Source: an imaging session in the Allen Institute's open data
# VIP interneurons in visual cortex: most are suppressed by strong patterns, but a few deep cells fire when the pattern ends

A grey screen meant two different things to the VIP interneurons in this mouse's primary visual cortex. More than half were active when the screen stayed grey for minutes, and much quieter in the one-second grey gaps between strong moving patterns. Five cells, all in the deeper planes, did the opposite. They fired in the gaps and faded when the grey went on.

The population as a whole was governed by a contest between the animal's movement and the strength of the image. A pattern that had no net effect in the resting mouse became strongly excitatory when the mouse moved. A strong pattern drifting fast cancelled most of what movement could add. These results come from one hour in one animal, and every mechanism offered for them is an inference.

## The circuit and the experiment

VIP cells are inhibitory neurons named for the vasoactive intestinal peptide they contain. Other work has shown that they mainly inhibit somatostatin (SST) interneurons, which inhibit the excitatory pyramidal cells and also inhibit VIP cells in return. Active VIP cells therefore tend to release the cortex from inhibition. Locomotion recruits them. Faint gratings excite them and strong ones suppress them, while SST cells favour strong gratings (Millman and colleagues, eLife, 2020).

The mouse was a four-month-old female whose VIP cells made the calcium indicator GCaMP6f. She watched a screen from a wheel, with no task or reward. Eight planes, 400 µm wide and 75 to 415 µm deep, were imaged about 9.5 times a second. They held 90 distinct cells with clear activity, counting only once any cell that appeared in neighbouring planes. Dim or silent cells would have been missed.

Striped gratings drifted in one of eight directions for two seconds, separated by one second of grey, over 1,120 trials, 25 of them left blank. Two blocks varied contrast from 5 to 80% at a drift rate of 1 Hz. Two others held contrast at 80% and varied the rate from 1 to 15 Hz. Six minutes of steady grey divided the session in half.

The mouse shuffled more than she ran. The wheel moved faster than 1 cm/s for 20% of the time, in bouts with a median length of 1.2 seconds. Even so, 84 of the 90 cells followed these movements. Below, "moving" trials are those averaging over 1 cm/s and "still" trials those under 0.3 cm/s.

Activity is given in units of 1% change in fluorescence (ΔF/F), and a "response" is the change from just before a grating. A constant background in the images makes these values small, so the comparisons matter more than the absolute sizes. Bands and bars in the figures are standard errors across trials.

## Five deep cells fire in the gaps

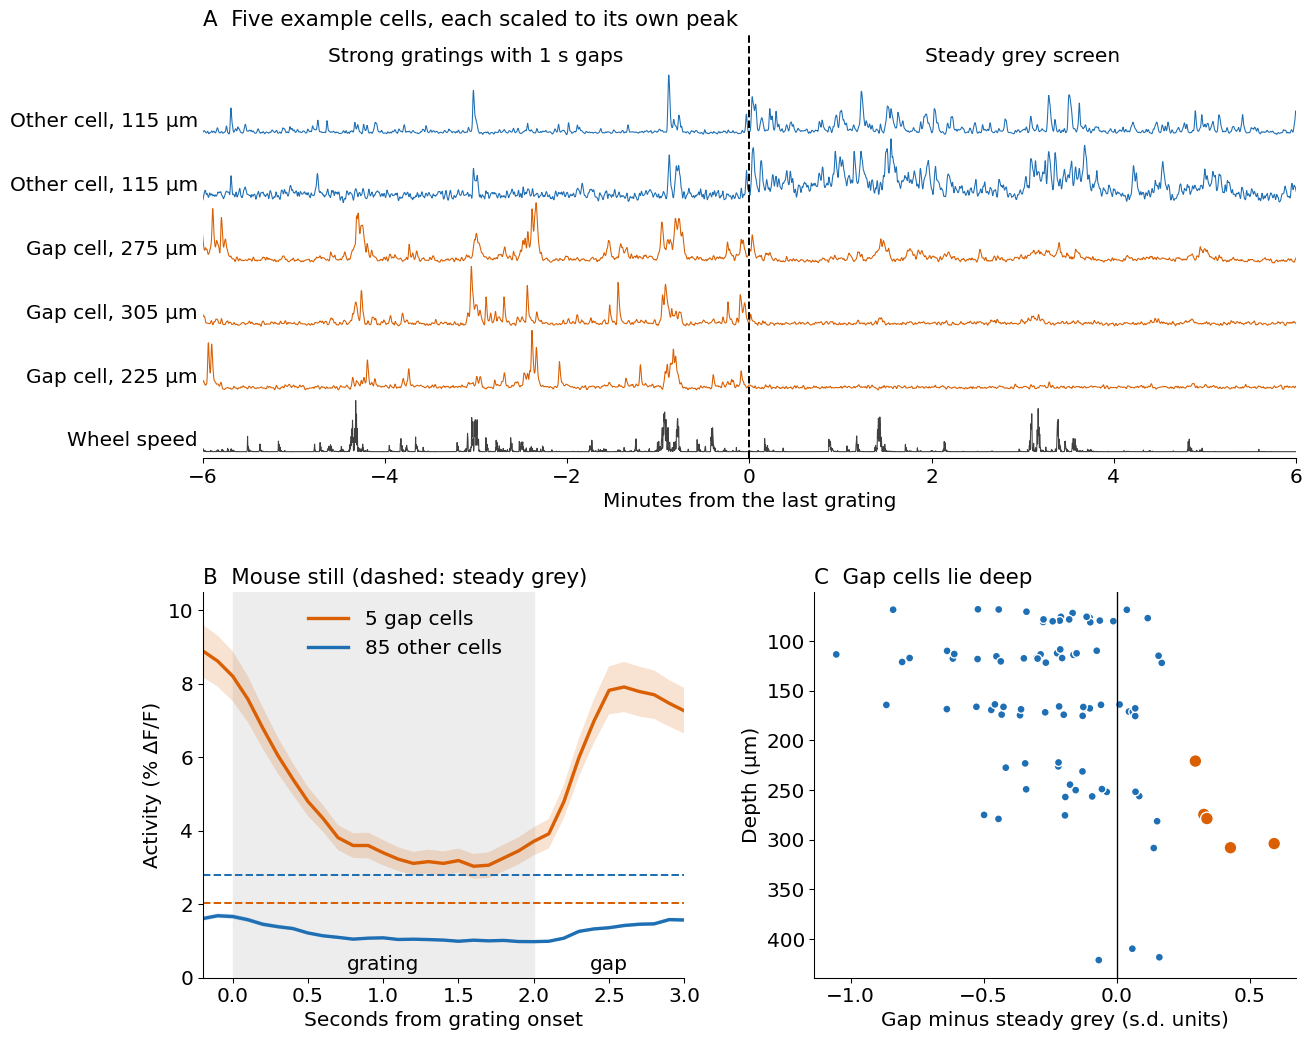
In the still mouse, 49 of the 90 cells were reliably more active on steady grey than in the gaps between strong gratings. They averaged 3.4 units on steady grey and 1.25 in the gaps, although the screen looked the same.

Five cells reversed this relation more than twofold. These "gap cells" averaged 2.0 units on steady grey, 3.2 late in a strong grating and 7.6 in the gap after it. They peaked 0.6 seconds after the grating vanished. Simple release from suppression would only have returned them to their resting level, so this was an overshoot. It came in intermittent bursts, with each cell clearly active in only about a quarter of the gaps. On the one occasion when the gratings stopped for minutes, the cells were back at rest within 20 seconds.

All five lay between 225 and 305 µm deep, around lower layer 2/3 or the top of layer 4. They made up 5 of the 27 cells at 225 µm or deeper, against none of the 63 above (p = 0.002, with the boundary chosen after the fact). A few other cells, shallow as well as deep, leaned weakly the same way. Deep cells also gave cleaner signals, and only eight shallow cells were as clean as the gap cells, too few to show that such cells are confined to depth.

Each gap cell kept its sign in both halves of the session, and the group rose again after 80% gratings in the contrast blocks, which played no part in picking it out. The overshoot remained more than 20 seconds after any brisk movement (6.8 against 1.9 units). The surrounding tissue rose only about a ninth as much as the cells did. Three of the five were visible in two planes and brightened in both, which argues against a shift in focus.

They may not be a single type. The two deepest rose most after fast gratings, by 8.4 units against 3.5 after gratings of 1 or 2 Hz, and were also strongly driven by faint ones. The other three rose most after slow gratings (4.3 against 1.3) and fired more after strong gratings than after faint ones. The gap cells were also ordinary VIP cells in one respect: movement on steady grey activated them about as much as it did the others.

One plausible mechanism is rebound firing when inhibition lifts. Another is excitation that outlasts the inhibition masking it. Other work has found VIP activity ramping up between familiar images in trained mice (Garrett and colleagues, eLife, 2020). The gap cells show that activity between stimuli can arise without a task, though the fixed timing here cannot separate rebound from expectation. Vip-expressing cells also include several molecular types, one of them in a subclass that gratings almost always suppress (Bugeon and colleagues, Nature, 2022). That the gap cells form a distinct molecular type is only a guess.

## Movement shifts the contrast at which excitation becomes suppression

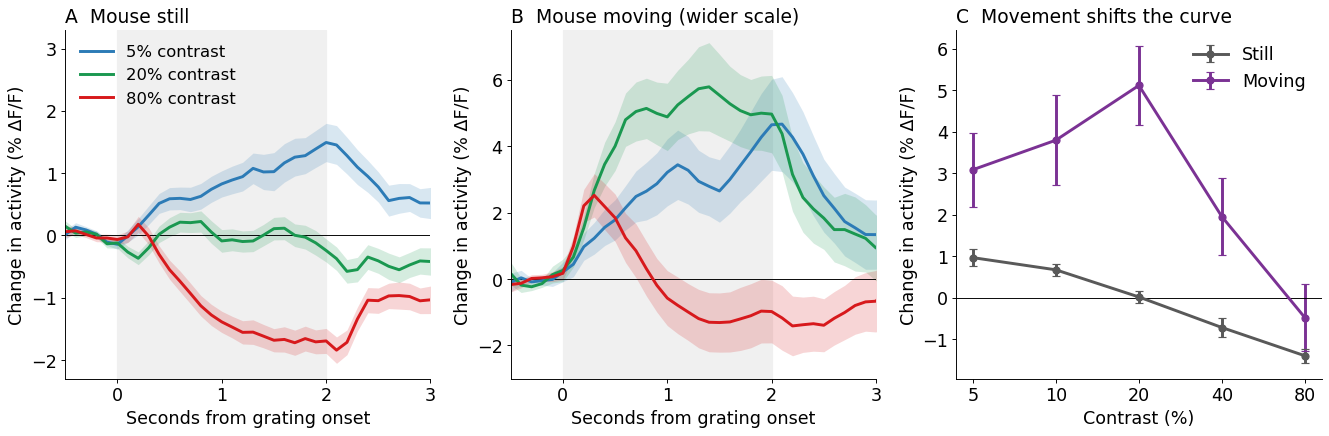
In the still mouse the population behaved as published work predicts. Gratings of 5 to 10% contrast excited 53 cells, and 80% gratings suppressed 62 and excited none. From 5 to 80% contrast, the mean response stepped down through +1.0, +0.7, 0.0, −0.7 and −1.4 units. Excitation and suppression balanced at 20% contrast (95% interval, 17 to 28%).

Movement changed the shape of this curve. The 20% grating, neutral at rest, now gave +5.1 units over 20 trials (p < 0.001 against still trials), and it was excitatory in both contrast blocks. Simply scaling up the resting responses cannot do this, because multiplying a zero response leaves it at zero. Whether the best contrast also changed is unclear. The 20% response was the largest, but not reliably larger than those at 5 and 10% (p = 0.23), and firing inferred from the fluorescence peaked at 10%.

The balance point moved up, but its new position is uncertain. It lay near 70% in the fluorescence and near 44% in inferred firing. Much of the response at 40% came from the first few gratings of the session, and without them inferred firing balanced near 32%. The shift in fluorescence was still present when trials were classed only by movement before the grating appeared, so it was not produced by gratings making the mouse move.

Movement also exposed a sequence within the response. A slow 80% grating first drove a burst of about 2.6 units, peaking at 0.3 seconds, which then drained away. At rest the burst was almost absent. Faint gratings instead built up activity across the full two seconds.

The likely explanation is that gratings send VIP cells both fast excitation and slower inhibition, the latter probably from SST cells. Movement would tip this contest towards the VIP cells, so that more contrast is needed to defeat them. The relevant signal may be arousal more than stepping, though only the wheel was available to judge it. On still trials, activity during gratings of 20% or less was 5.8 units within five seconds of a brisk movement, 3.8 at five to ten seconds and 2.5 after forty. That tail is much slower than the indicator and would suit a neuromodulator such as acetylcholine.

## Fast drift cancels most of the movement boost

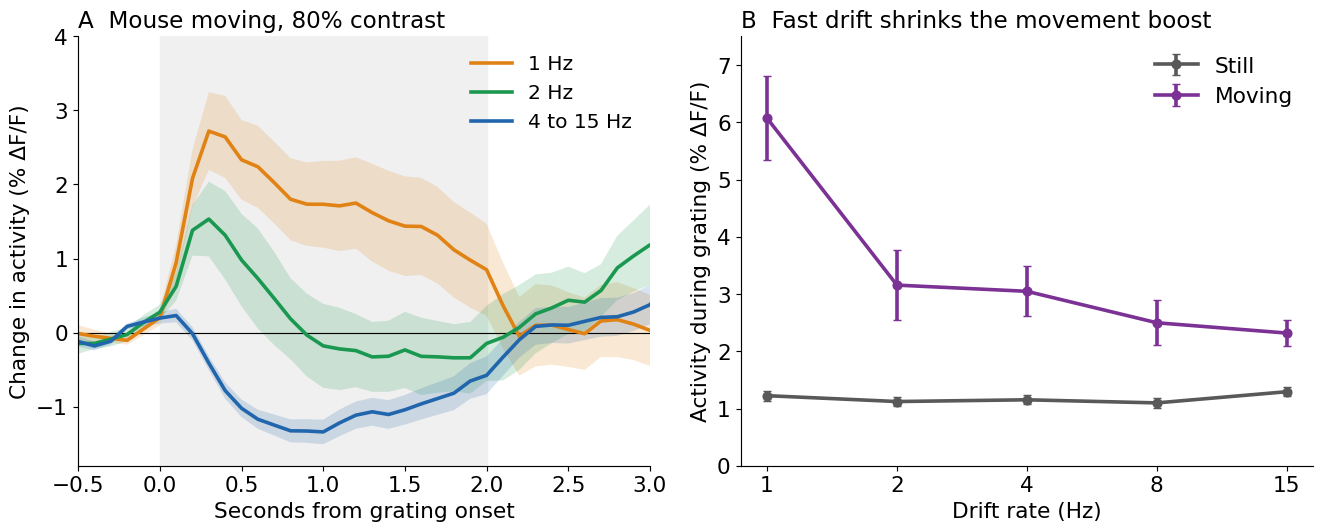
At rest, drift rate seemed not to matter to the population. Strong gratings held it near 1.2 units at every rate, probably close to its floor. Movement revealed a large difference. It lifted activity to 6.1 units during 1 Hz gratings, but only to about 3.2 at 2 Hz and 2.6 at 4 to 15 Hz (p < 0.001, slowest against fast).

In the moving mouse, the slow 80% grating brought the cells to about the same level here as in the contrast blocks. They started lower among strong gratings, however, so the same stimulus now produced a net rise of 1.7 units. The balance between excitation and suppression therefore depends on what came before.

The boost from movement was 8.4 units during gratings of 20% contrast or less, about 4.9 during strong slow gratings and 1.4 during strong fast ones. The opening burst shrank too. It was roughly halved at 2 Hz and gone at 4 Hz, where activity was already falling 0.3 seconds after onset.

Slow and fast gratings were mixed within the same blocks, and the mouse moved at similar speeds during them (4.2 and 4.0 cm/s). The difference appeared in both blocks, survived allowance for activity before the grating, and had the same sign in 84 of 90 cells.

The gap cells largely escaped this cancellation. In the last half second of a fast grating, movement raised them from 3.3 to 14.3 units, while the other cells went from 1.0 to 2.2. Under strong, fast stimulation, these five cells therefore carried about a third of the movement signal in the whole population.

Other work has shown that locomotion boosts VIP responses to small stimuli but not to large ones, for which it boosts SST cells instead (Dipoppa and colleagues, Neuron, 2018). This session suggests that drift rate acts as a similar gate. The excitation reaching VIP cells may prefer slow motion, or fast motion may recruit their inhibition sooner. The loss of the opening burst fits both accounts.

## One grating sets the starting level for the next

Most cells recovered from a strong grating too slowly for a one-second gap. On 16 occasions a blank trial followed an 80% grating, stretching the gap to four seconds. On the nine when the mouse stayed still, the cells that favoured steady grey remained near their suppressed level for about 2.5 seconds, and by the end had climbed less than halfway to their usual grey level. When she moved, they passed that level within three seconds. Such slow recovery at rest would explain why they stayed quiet throughout a train of strong gratings.

The effect carried into the next trial. In the still mouse, activity during a faint grating was 2.2 units if the preceding grating had been 40 or 80%, and 3.2 if it had been faint (p = 0.013). The whole difference in fluorescence was already present before the new grating appeared, and the rise on top of it was similar. History seemed to move the starting level more than the sensitivity.

Across all contrast trials, and allowing for movement, activity was 1.6 units lower in the first gap after a strong grating than after a faint one, and 0.5 lower in the second. No difference was detectable in the third, seven seconds later. Repeating the same direction added no suppression.

Lingering inhibition, or adaptation of the excitatory cells that drive VIP cells, could produce such a memory. Two results limit the claim. Activity after a neutral 20% grating was just as low, so part of the effect may be persistence of what faint gratings evoke. Some is also lingering calcium: inferred firing showed no clear difference late in the first gap, although it was about a fifth lower during the next faint grating.

## The cells share a direction bias for faint gratings

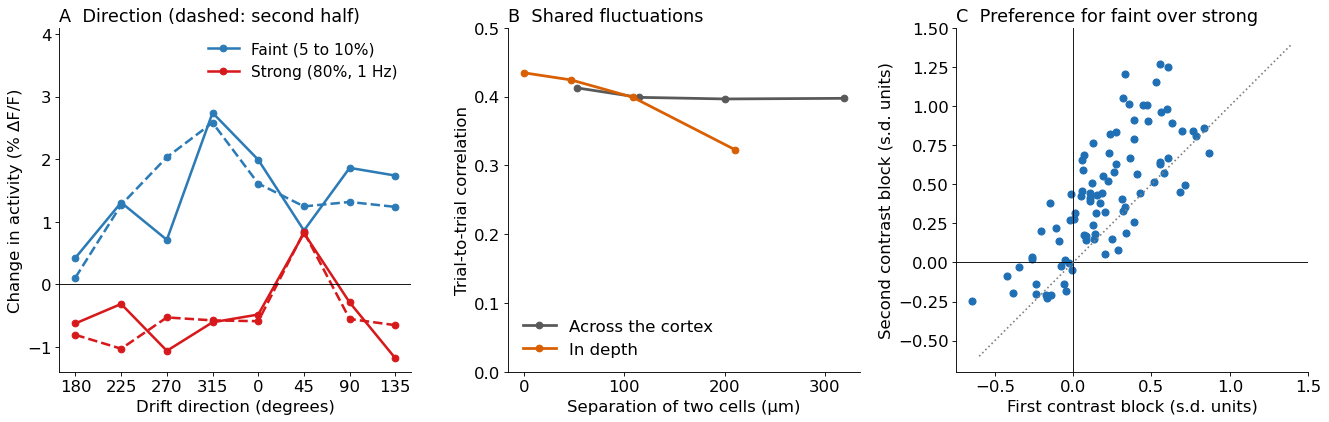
Faint gratings drove the population best at 315° and worst at 180°, giving 2.7 against 0.3 units after allowing for movement (p = 0.004 against shuffled directions). The same peak and trough appeared in both halves of the session (panel A), and the peak remained on still trials alone. Of 17 individually tuned cells, 10 preferred 315° and four preferred the neighbouring 0°.

In the convention of Millman and colleagues, assumed here, 0° is front-to-back motion, the flow an animal sees when it moves forward. They found that nearly all VIP cells preferred this direction or an adjacent one. The bias here agrees, but it was oblique and broad, and most other directions gave about half the peak response. A bias common to so many cells probably comes from input that they share.

Strong slow gratings showed no secure bias. At 45° the response was +0.8 units in each half of the session, whereas the other seven directions averaged between −0.4 and −0.9 (p = 0.018, or 0.055 when trials were compared by rank). But this peak came from six moving trials among the 29 in that direction, and it was absent in the still mouse (p = 0.28).

## Depth separates the cells more than horizontal distance does

The cells rose and fell together, with one common signal accounting for 40% of their variance. Trial-to-trial fluctuations were as similar between cells more than 250 µm apart across the cortex (correlation 0.40) as between cells 25 to 75 µm apart (0.41). Only a very slight local preference emerged beneath the common signal.

Depth mattered more (panel B). The correlation fell from 0.43 within a plane to 0.32 between cells more than 150 µm apart vertically (p < 0.001). Without the gap cells it still fell, from 0.44 to 0.35. Planes differed in image quality, but the fall survived allowance for each cell's measurement noise. Preference for faint over strong gratings, however, showed no reliable overall trend with depth (rank correlation 0.18, p = 0.09).

This pattern would arise if a widely branching arousal input reached the whole patch, while other inputs differed between layers.

## Cells keep their broad contrast preference for half an hour

The two contrast blocks began 34 minutes apart. A cell's preference for faint (5 to 10%) over strong (40 to 80%) gratings in the first predicted its preference in the second, with a rank correlation of 0.78 (panel C). Sixty-seven cells favoured faint gratings both times and 14 favoured strong ones both times. That makes 81 consistent cells, where chance would give 60. The preference for faint gratings was larger in the second block, when the mouse moved more, and most of that increase disappeared on still trials.

The minority's preference for strong gratings depended on movement. Slow 80% gratings excited these cells by about 5.6 units when the mouse moved, in the drift-rate blocks as well as the contrast blocks, but did not excite them at rest. On still trials alone, only three cells favoured strong gratings both times, although the cells largely kept their order (0.64). Movement thus exposed a lasting difference between cells, perhaps in how much inhibition strong gratings send to each.

Finer properties repeated poorly. Among 67 contrast-tuned cells, the exact best contrast matched between blocks in only 27%, against 20% by chance. Direction curves for faint gratings had a median correlation of 0.37 between halves. Limited trials and changing arousal are enough to make such estimates unsteady, so this is not evidence of rewiring. Signal size changed more than twofold in 11 cells, but changes in size closely tracked resting brightness (0.81), which points to slow drift of focus.

## What this suggests about the circuit

In this mouse, VIP activity was not a plain report of movement. It was highest when the animal was active and the image was weak or moderate, and it was pushed down by strong, fast patterns and, at rest, stayed low for a few seconds afterwards. If these cells disinhibit pyramidal cells as they do in other experiments, the cortex would receive extra gain when an alert animal faces a weak signal, and lose it when the signal is already ample. In the resting mouse, the deep gap cells could add a different, intermittent message, that strong stimulation has just ended. Neither SST nor pyramidal cells were recorded here, so these consequences remain predictions.

